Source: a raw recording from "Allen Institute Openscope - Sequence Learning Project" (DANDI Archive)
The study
Head-fixed mice on a wheel passively watch three 2 s natural movie clips (A, B, C). Four visual cortical areas are imaged at two depths each, before, during and after training on fixed A-B-C, to ask whether neurons come to predict a learned sequence and whether this is common to several areas.

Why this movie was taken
One routine recording of many, not chosen for its content. Awake male mouse 684475 (105 days, Cux2-CreERT2;Camk2a-tTA;Ai93), one earlier A-B-C training session on record; 56 min into this session, in random order after 500 A-B-C repeats. Two-photon, anteromedial visual cortex (AM), 170 µm deep; GCaMP6f in upper-layer excitatory neurons brightens when a cell fires. Left: fluorescence. Right: dF/F against each pixel's clip median, 0% black to +36% white; steady brightness is removed. Flickering speckle is noise. 142 frames, about 0.42 s apart, 0-59.26 s; 4 raw frames averaged each, motion-corrected, cropped, shrunk, smoothed. Pixels 1.21 µm. Cell segmentation failed. Running speed 0 throughout. Stimuli (G = grey), every 2 s from -1.2 s: B C A G C C C B B G C A G G A C C B B G G C B B G C A A C C C.

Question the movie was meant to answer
Which spots, if any, change brightness, when, and is there any relation to the clips or grey screen?

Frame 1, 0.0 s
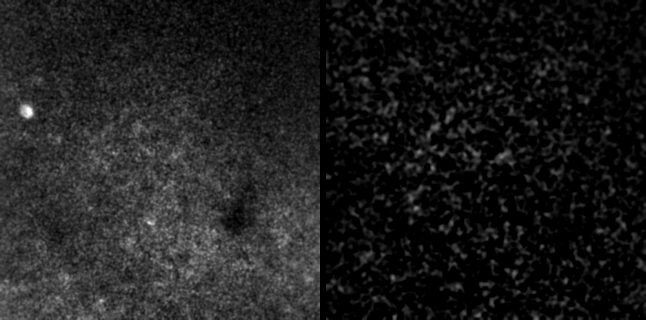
The system is a patch of upper-layer excitatory neurons in AM, a higher visual area, 170 µm below the surface of an awake mouse's cortex. When one of these neurons fires, calcium enters through voltage-gated channels and binds GCaMP6f, which brightens quickly and fades over several hundred milliseconds as the cell clears the calcium. Sparse firing is typical of these layers, so silence in most cells would not mean the circuit is unresponsive. The mouse has seen A-B-C hundreds of times, and the random order now tests whether any response follows a clip itself, its unexpected order, or neither. Stillness on the wheel removes running as a cause, though arousal could still vary.

At this moment clip B has been on for 1.2 s, and the population looks quiet. Diffuse fluorescence, probably from packed dendrites, axons and dim somata, fills the tissue, while a dark gap without indicator is probably a blood vessel. One compact cell-like body is strongly bright but has no matching dF/F signal, so its brightness is baseline; it may be overfilled with indicator or unhealthy. A faint dF/F cluster near the middle of the tissue barely exceeds the speckle, so a single frame cannot establish it as a response to B.

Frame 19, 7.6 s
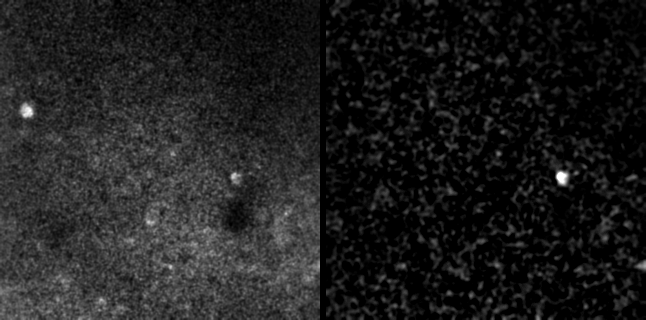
Individual neurons fire in brief, sparse bursts, and not only while clip C is playing. At 0.4 s, late in B, a cell cut by the right edge is saturated in dF/F and an upper cell is faintly bright. The edge cell then fades stepwise, so its trace at 1.3 s is a tail from B. About 0.5 s into C (1.3 s), two widely separated cells brighten. By 2.5 s, late in the same clip, both have faded and two others are weakly bright, one near the centre of the field.

Just after C gives way to A (2.9-3.4 s), an upper-left cell and another cell at the right edge rise weakly. At 4.2 s, 1.4 s into A, the always-bright left-edge cell brightens by about 30%, with short processes showing beside its soma, and is nearly at baseline one frame later. A cell that bursts and clears calcium this way is a working neuron. Grey brings only one weak spot.

C then returns, and 0.8 s into it a cell beside the presumed vessel rises by nearly 50%, visible as a new soma-sized spot in raw fluorescence. It rose only marginally 0.5 s into the first C, so either a variable C response or spontaneous firing would fit.

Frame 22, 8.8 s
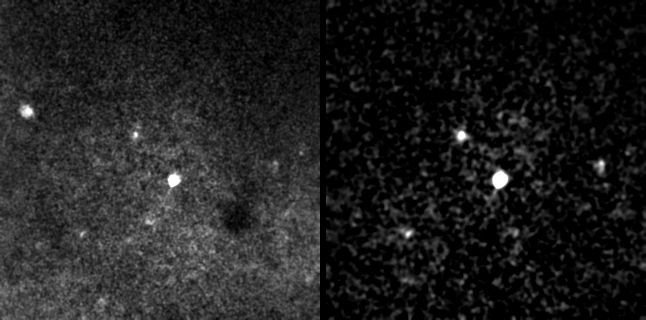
Activity passes from one small set of neurons to another during the second half of clip C. The vessel-side cell dims by 8.0 s and is gone from dF/F by 8.4 s, as expected when firing stops and the cell clears its calcium. The edge signal fades alongside it. At 8.4 s, 1.6 s into C, three other sites brighten: one is already past its peak by 8.8 s, while the upper and central ones are still climbing. The central cell becomes the strongest signal so far, at about 80% above baseline, probably from a burst of spikes. A thin process leading from its soma is now visible in raw fluorescence, probably a dendrite filled with calcium by back-propagating spikes. A weaker spot beyond the vessel joins at 8.8 s.

The next C starts at about 8.8 s, but the central and upper cells began rising before it, so the switch did not trigger them. The central cell was also weakly bright at nearly the same phase of the first C (2.5 s). That makes late-clip content a good candidate for its drive, though two events do not exclude chance; the coming C repeats will test this.

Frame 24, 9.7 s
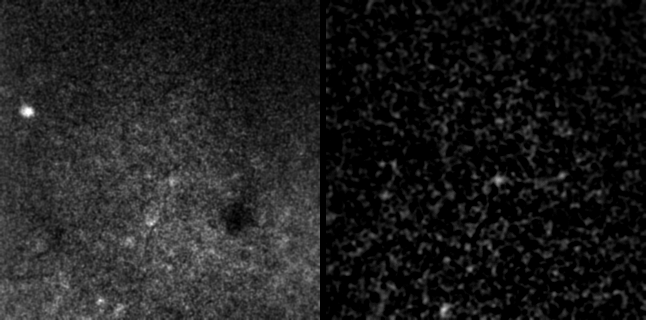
The active neurons fall quiet together as the second C begins. The central cell is already dimmer by 9.2 s, 0.4 s into the clip, and only a faint trace remains at 9.7 s. Its dF/F is saturated at 8.8 and 9.2 s, so raw fluorescence shows the early decline better. The upper cell has nearly faded by 9.2 s, as have the weaker spots. This speed fits GCaMP6f decay once the bursts end, probably around the clip switch, with the smaller signal reaching baseline sooner.

The new C has not yet recruited a comparable group. The vessel-side cell, strong 0.8 s into the previous C, makes at most a marginal rise at 9.2-9.7 s, far below its earlier burst. If early C drives this cell, the drive is weak or unreliable this time; adaptation to repetition or trial-to-trial variability could reduce it. A weak spot near the lower border appears at 9.7 s, too little yet to call a response. The late-clip cells remain untested in this repeat.

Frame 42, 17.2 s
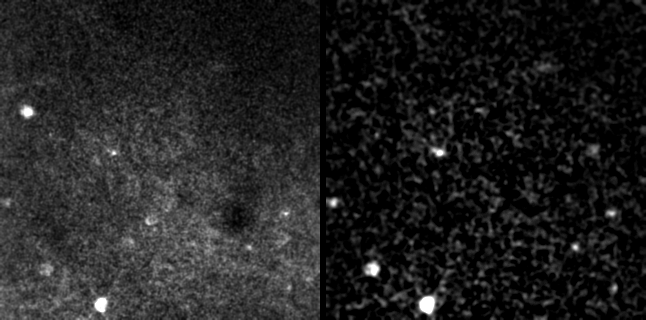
The central neuron fires again at the end of both remaining C clips, strong evidence that something late in C drives it. Nearly silent at 10.1 s, it saturates dF/F at 10.5 s, 1.7 s into the second C, and peaks at 10.9 s with the upper cell beside it. It is quiet at 12.2 s, then saturates again at 12.6 s, just before the third C ends. Both rises come before the clip changes. The upper cell hardly joins the third time. Two neighbouring lower-left sites fire 1.4-1.8 s into that C, as they did at 8.4 s, and only one lingers weakly into B.

Late B brings back a different neuron. An upper cell, faintly bright late in B at 0.4 s, brightens at 14.7 s and again at 16.4-16.8 s, a first candidate for a late-B response. A tiny spot, perhaps a dendrite in cross-section, is bright at 16.0 s, weaker at 16.4 s, and bright again at 17.2 s, 0.4 s into grey, when at least five other sites are active, including a saturated cell at the lower border. This largest group so far could reflect late-B drive, an offset response or a spontaneous event.

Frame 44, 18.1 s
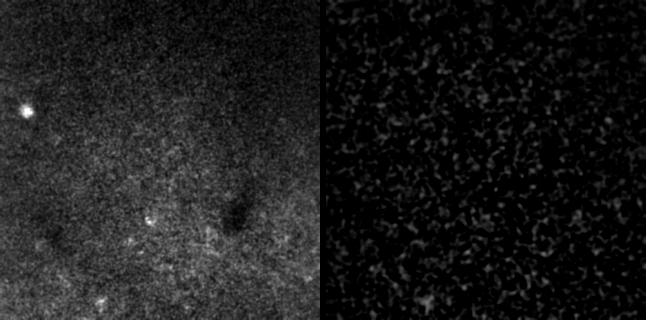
The population falls silent while the screen stays grey, so the burst of activity at 17.2 s was brief rather than a sustained response to grey. Most of its members, including the bright lower-left cell and the tiny central spot, are gone from dF/F by 17.7 s. The lower-border neuron outlasts them: it is still strong at 17.7 s and leaves only a faint trace at 18.1 s. It probably fired more spikes or stopped later, leaving more calcium to clear. At 17.7 s its raw signal looks ring-like, fitting an indicator largely excluded from the nucleus. A weak spot near the tiny central one appears only at 17.7 s, too briefly to count as recruitment.

Late-B drive, a grey-onset response and a spontaneous event all remain possible. Resting somata elsewhere in the field did not dim as the spots vanished, so a shift in depth is an unlikely cause, and the border cell's stepwise fade looks like calcium clearance.

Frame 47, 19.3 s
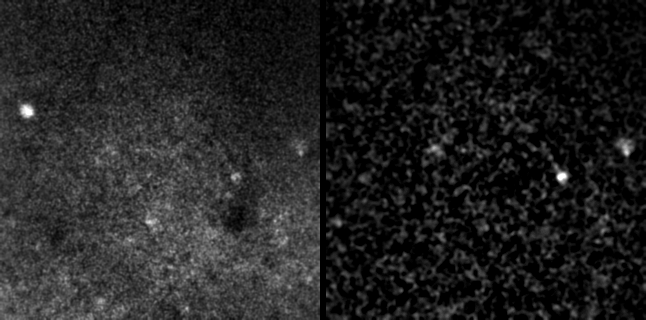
A small set of neurons activates around the change from grey to C, but not all at once. At 18.5 s, before C starts at 18.8 s, the tiny spot that was bright in late B and early grey is active again, and a site near the right edge is weakly bright, so C cannot have triggered their first rise. Both saturate or nearly saturate dF/F at 18.9 s, and C could have added to that. They then fade by 19.3 s.

At each site a compact core outshines a softer halo, and the core dims more. The core may be a dendrite in cross-section, where a high surface-to-volume ratio clears calcium quickly, beside or part of a more slowly clearing soma.

The vessel-side cell behaves differently: dark at 18.9 s, it saturates dF/F at 19.3 s, about 0.5 s into C, with a thin process, probably a dendrite, extending from it. It fired 0.8 s into an earlier C (7.6 s) and not during A, B or grey since, so an early-C response is now a better explanation than chance, though two of the four earlier Cs raised it only marginally and one not at all. The late-grey onsets show that not every burst needs a clip.

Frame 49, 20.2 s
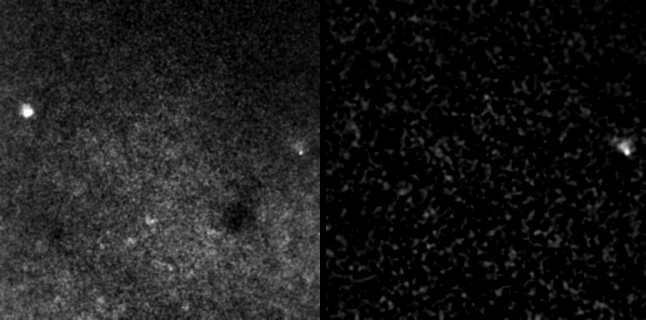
Midway through C, the neuron just above the vessel stops firing while the right-edge site stays active. The vessel neuron's dF/F is clearly weaker at 19.8 s and gone by 20.2 s, 1.4 s into the clip, with its thin process lost too. That fast decay suggests a short burst rather than firing sustained throughout C.

The two sites first active in late grey behave differently. At 19.8 s their compact cores brighten again, so the fading at 19.3 s was only a pause. The left core then vanishes within one frame, but the right core and halo persist at 20.2 s, probably through repeated spikes. The cores' faster rise and fall fits small dendritic compartments, although separate neurites beside the somata remain possible. Rising together twice hints at shared input, but two coincidences are weak evidence.

The central neuron, which has fired late in each of the four earlier Cs, weakly in the first, is still quiet, but its usual phase has not quite arrived.

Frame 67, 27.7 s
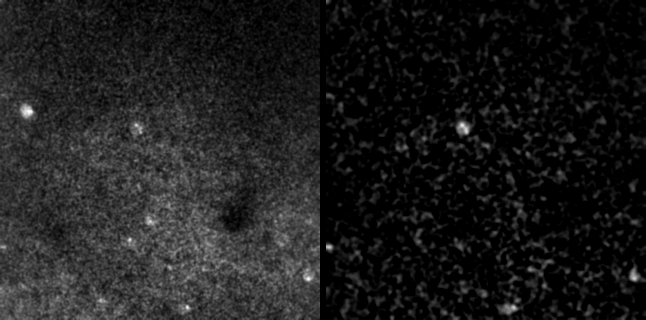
The central neuron now misses a C ending for the first time: it stays dark at 20.6 and 21.0 s, either side of the switch to A, so its late-C response can fail.

The onset of A instead recruits another set. At 21.0 s, 0.2 s into A, an upper-left cell and a cell cut by the right edge brighten sharply and stay bright at 21.4 s, when a lower-border cell joins. The first two also rose just after A began at 2.8 s. All are quiet by 22.7 s, and the population stays almost silent through the first grey. When A returns after grey, the right-edge cell fires again at 26.9-27.3 s, within about 0.1 s of onset, while the upper-left cell does not. Three A showings out of three make the right-edge cell a strong early-A candidate, and C need not come first.

Other bursts need no clip. A lower-right neuron saturates at 25.2-25.6 s, deep in grey, its bright ring around a dark centre fitting cytoplasmic GCaMP6f, and another near the lower border at 26.1 s. The lower-right cell fires again at 27.3 s, in A, and is fading at 27.7 s, when an upper-central cell and a left-edge spot appear.

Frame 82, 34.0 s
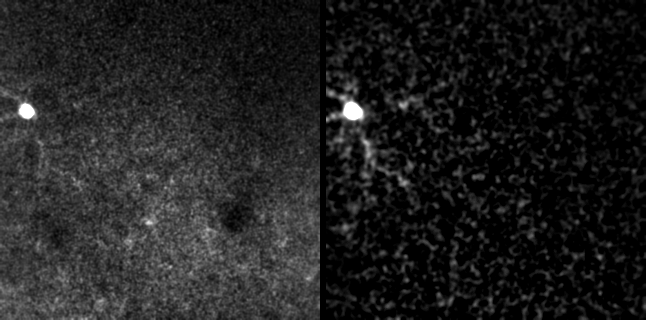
The always-bright neuron near the left edge now fires much harder than at 4.2 s. At 34.0 s, 1.2 s into B, its soma saturates dF/F and a long, curving dendrite lights up with nearby shorter processes, probably because back-propagating spikes admit calcium there. High baseline indicator may help make such thin branches visible. It gave no signal at this same phase of B at 0 s, and its earlier burst fell in A, so B alone does not reliably drive it.

Before this, the lower-right neuron fires through late A, peaking at 28.2 s, and again at 29.0 s in C, so it follows no one clip. The central neuron then returns at the end of both Cs. It saturates at 30.7 s, 1.9 s into the first, and is fading at 31.1 s. It rises again at 31.9-32.4 s, peaks at the C-to-B switch (32.8 s) and is still bright at 33.2 s. The upper cell joins it only the second time, at 32.4-32.8 s. The central cell has now marked six of seven C endings, whether C or B follows, and its rises begin before the switch, so late-C content is the likely drive.

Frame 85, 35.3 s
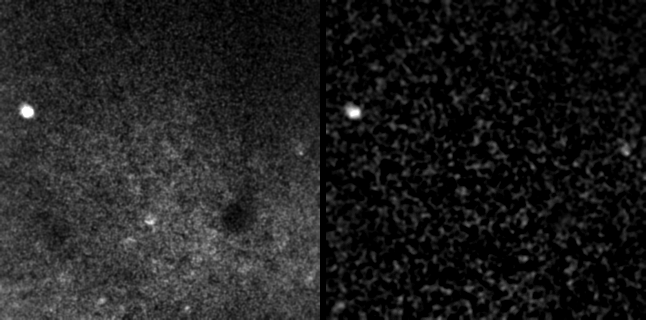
The bright left-edge neuron has probably stopped or greatly slowed its firing and is now clearing calcium, from its dendrites first and then its soma. The long dendrite and shorter processes are lost in the noise by 34.5 s, while the soma still saturates dF/F. The soma's unsaturated rim shows a steady fall, by roughly 40% in the first frame and to about a quarter by 35.3 s. Thin dendrites have more membrane per volume for pumping calcium out, and their weaker signal would also reach the noise floor sooner. The same soma lost about two thirds of its smaller signal in one frame after the 4.2 s burst. Abundant indicator, which buffers calcium in both cases, is therefore not enough to explain the slower fade; a larger calcium load or a few late spikes could.

The second B, from 34.8 s, has not visibly re-excited this neuron, but the 1.2 s phase of its earlier peak is still ahead. Two small lower-border spots appear only at 34.5 s, late in the first B, while the upper cell with late-B bursts stays dark. A weak signal at 35.3 s comes from the right-edge core-and-halo site active during the earlier C, so that site is not C-specific.

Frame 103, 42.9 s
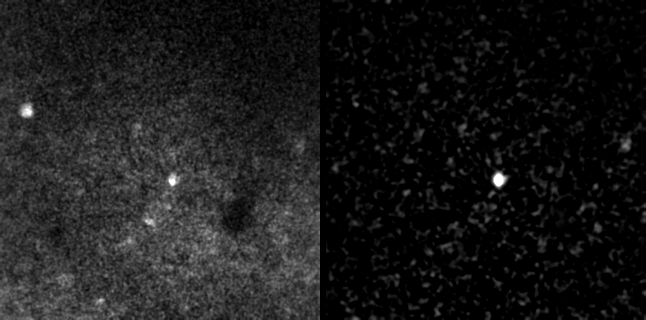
Three neurons now return at their expected clip phases, while others fire without regard to the screen. The upper cell saturates or nearly saturates at 36.6 s, 1.8 s into the second B, and fades into grey: its fourth late-B burst, with a miss only in the B just before. The vessel-side neuron rises at 41.2 s and peaks at 41.6 s, 0.8 s into C, joined by a cell beyond the vessel. The central neuron is dark through 42.5 s, then saturates at 42.9 s, 0.1 s after C gives way to B, so this time it fires right around the switch.

The right-edge site spans B, grey and C. Its compact core flares at 35.7-37.0, 39.1-39.5 and 41.2 s, while the halo persists between, suggesting repeated firing unrelated to any one clip. The lower-border neuron that fired in grey at 17.2 s saturates again at 37.0-37.4 s, just after B ends, but its further firing at 39.1-39.9 s shows that this is not simply an offset response.

The left-edge neuron fades through the second B without a second burst and is almost at baseline by 37.0 s, then shows only a faint rise in grey.

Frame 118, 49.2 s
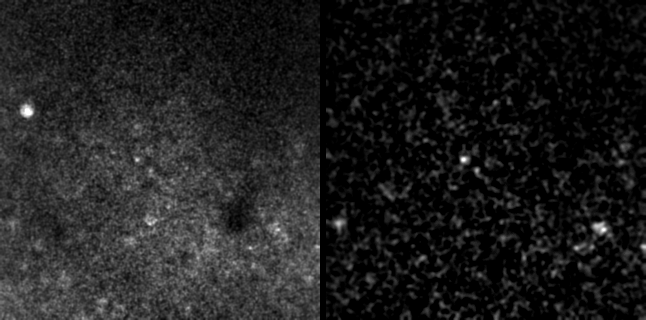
One neuron now looks B-specific. The upper cell fires weakly at 44.6 s and strongly at 46.7 s, late in each B, as it has in six of the seven Bs, and never during A, C or grey except as a tail. A lower-central cell joins it weakly at 44.6-45.0 s, as it did at 36.6 s.

The central neuron is gone from dF/F by 43.7 s. It stays dark 0.2 s after the B-to-B switch (45.0 s) and 0.3 s into grey (47.1 s), so a stimulus change alone does not drive it, which favours late-C content.

Other activity crosses stimuli. The right-edge site is active at 43.7 s, flares at 45.4 s in B and returns at 47.9 s in grey. A tiny spot below the vessel, perhaps a neurite in cross-section, accompanies it at 43.7 and 47.9 s. A cell at the left edge saturates at 45.4 s, but it also fired in grey at 17.2 s. The bright left-edge neuron shows no rise in either B, so its burst at 34.0 s was probably not B-locked.

At 49.2 s, 0.4 s into C, several sites brighten that were dark at 48.8 s, including the cell beyond the vessel, which also fired early in the last C.

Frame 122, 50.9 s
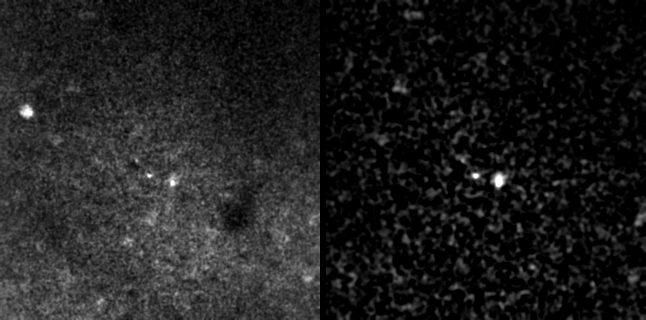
Two neurons now fire in sequence through clip C, repeating the order seen at 7.6 then 8.8 s and at 41.6 then 42.9 s. The neuron just above the vessel is dark at 49.2 s, bright at 49.6 s, 0.8 s into C, and back in the noise by 50.0 s. This is its fourth clear burst near this phase, all in C, which strengthens an early-C link despite several Cs without one. The cell beyond the vessel is active with it at 49.2-49.6 s, shrinks to a compact core and is gone by 50.0 s.

The field stays nearly silent at 50.0 and 50.4 s. The central neuron then saturates dF/F at 50.9 s, 0.1 s after C gives way to A. Its peak has now come near the end of C before C, B and A, so the next clip's identity does not matter. It has missed only the C that ended at 20.8 s. Several earlier rises preceded the switch, which favours late-C content over clip offset.

The same frame catches the start of A. A tiny spot beside the central cell brightens, as it did at A onset at 26.9 s, and the upper-left and right-edge cells of earlier A onsets begin to rise.

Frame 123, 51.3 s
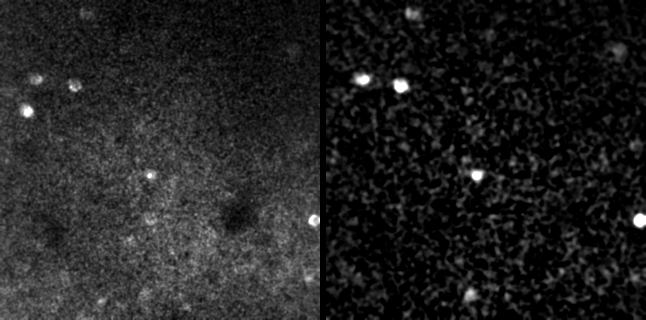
The onset of A again recruits its own group of neurons, just as the central neuron drops out. Two upper-left cells and one cut by the right edge saturate dF/F at 51.3 s, 0.5 s into A, the edge cell by about 70%. Their ring-like raw signals fit somatic calcium reported by cytoplasmic GCaMP6f. A lower-border cell and a top cell are weaker. The right-edge cell has now fired at the start of all four As, after C or after grey, and one upper-left cell in three of them; the lower-border cell also fired early in the first two. Such recurrence makes an early-A visual response more likely than a shared spontaneous event. The second upper-left cell and the top cell have no clear earlier A response, so some of this group may have been recruited by chance or by a passing change in excitability.

The central neuron falls from saturation into the noise within one frame, so its burst was probably short. The tiny spot beside it instead persists and gains a faint halo, making a separate small neuron more likely than a dendrite of the central cell.

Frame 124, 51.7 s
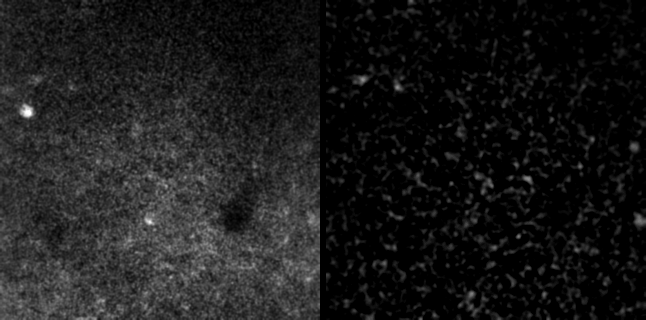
The group of neurons that fired early in A shuts down almost together, so its activity was a brief burst and did not carry on through the clip. By 51.7 s, 0.9 s into A, the two upper-left cells have dropped from saturated dF/F to weak remnants and have nearly lost their ring-like raw signals. The right-edge and lower-border cells leave only faint traces, and the top cell is in the noise. No new set takes over.

Firing that stops followed by calcium clearance fits these remnants. Resting somata and the bright left-edge neuron keep their brightness, which argues against a depth shift. The right-edge and upper-left cells had also fallen quiet by about 1 s into A at 3.8 and 21.9 s, so a short response to the opening of A fits best.

The tiny spot near the centre is also lost within one frame. That weakens the previous note's preference for a separate small neuron, since a fast-clearing neurite would fit equally well.

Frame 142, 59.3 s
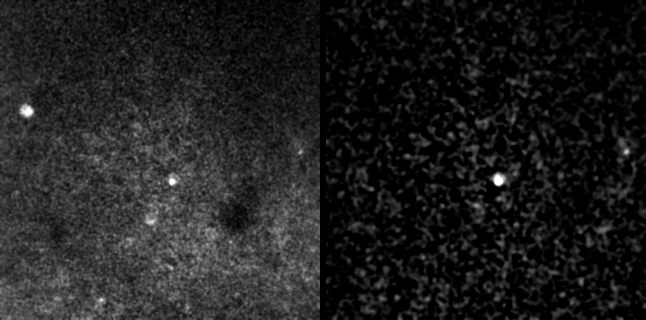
The early-A and late-C responses both return, so this patch carries clip information in several of its cells. At 53.4 s, 0.6 s into the repeated A, the right-edge cell saturates dF/F, with weak upper-left and lower-border cells. The right-edge cell has now answered all five As. The repeat follows another A, so C or grey need not precede it.

The central neuron is dark at 55.5 s, 0.7 s into C, but saturates at 56.7 s, at the end of that C, and is gone by 57.2 s. It is dark again at 58.4 s, peaks more strongly at 58.8 s, where the second C gives way to the third, and is fading at 59.3 s. That last signal is therefore calcium left from a burst at the end of C. The upper cell begins at 58.4 s and peaks with it. The central cell has now marked ten of eleven C endings, the first one weakly.

The neuron above the vessel stays dark through the first two Cs and early in the third, so its early-C response is unreliable and the C sequence often incomplete. The right-edge core and halo return weakly at 58.8-59.3 s, again without clip specificity.

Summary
Upper-layer excitatory neurons in AM fire briefly and sparsely. Each burst admits calcium, GCaMP6f brightens, and most signals fade within about a second. Over 59 s activity passed among small sets of cells, and several returned at fixed moments of a clip. A central neuron fired at C endings (8.8, 10.9, 12.6, 30.7, 32.8, 42.9, 50.9, 56.7 and 58.8 s, weakly at 2.5 s). A right-edge cell fired just after every A began (2.9, 21.0, 26.9, 51.3, 53.4 s), often with an upper-left cell. An upper cell fired late in B (0.4, 14.7, 16.8, 36.6, 44.6, 46.7 s). Other cells ignored the clips: a lower-right neuron fired in grey, A and C, and the bright left-edge neuron in A (4.2 s) and B (34.0 s). The mouse was still throughout, so running explains none of this. Quiet cells may still have spiked: with these indicators, population imaging misses most single spikes [PMC8060029].

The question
Yes. Among about 60 sites that flicker, three follow a clip too consistently for shuffled clip labels to reproduce. The central neuron marks ten of eleven C endings, missing only the one at 20.8 s. Its rises at 8.4, 10.5 and 12.6 s precede the switch, and it ignores B-to-B and B-to-grey switches, so late-C content is favoured over offset. The right-edge cell answers all five As, after C, grey or A, and the upper cell six of seven Bs. An upper-left and a lower-border cell are probably early-A cells too. The vessel-side cell fires only early in C (7.6, 19.3, 41.6, 49.6 s) but in a minority of showings. No site follows grey reliably. Brief firing at fixed movie moments with variable strength is known from V1 [PMC8397750]. The early-A cell stays silent when C is followed by B or C, so it shows no sign of expecting A; three cells cannot settle whether the population learned the sequence.

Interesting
1. The central neuron and an upper neighbour, which joins it at some C endings, may keep this response across days. In the same field three days earlier, during ordered A-B-C, both matched positions brightened around C endings. Confidence is high in the timing, moderate that the cells are the same. There A always followed C, so only the random order separates late C from early A. Matching more cells across sessions would show whether training changes such responses.

2. The left-edge neuron's dendrites darken before its soma (34.0-34.5 s), and the soma takes about 3 s to clear. After its smaller burst at 4.2 s it faded within a frame or two, so abundant indicator alone does not explain the slow fade; a larger calcium load or continued spikes may. Simultaneous electrical recording, with an unsaturated display, would separate them.

3. The right-edge core-and-halo site, distinct from the early-A cell, pairs a compact core with a softer halo; the core flares faster (18.9-20.2, 35.7-41.2 s). It could be a dendrite beside or belonging to a soma. Moderate confidence in the two kinetics, low in the anatomy. A high-resolution z-stack and faster imaging could trace it.

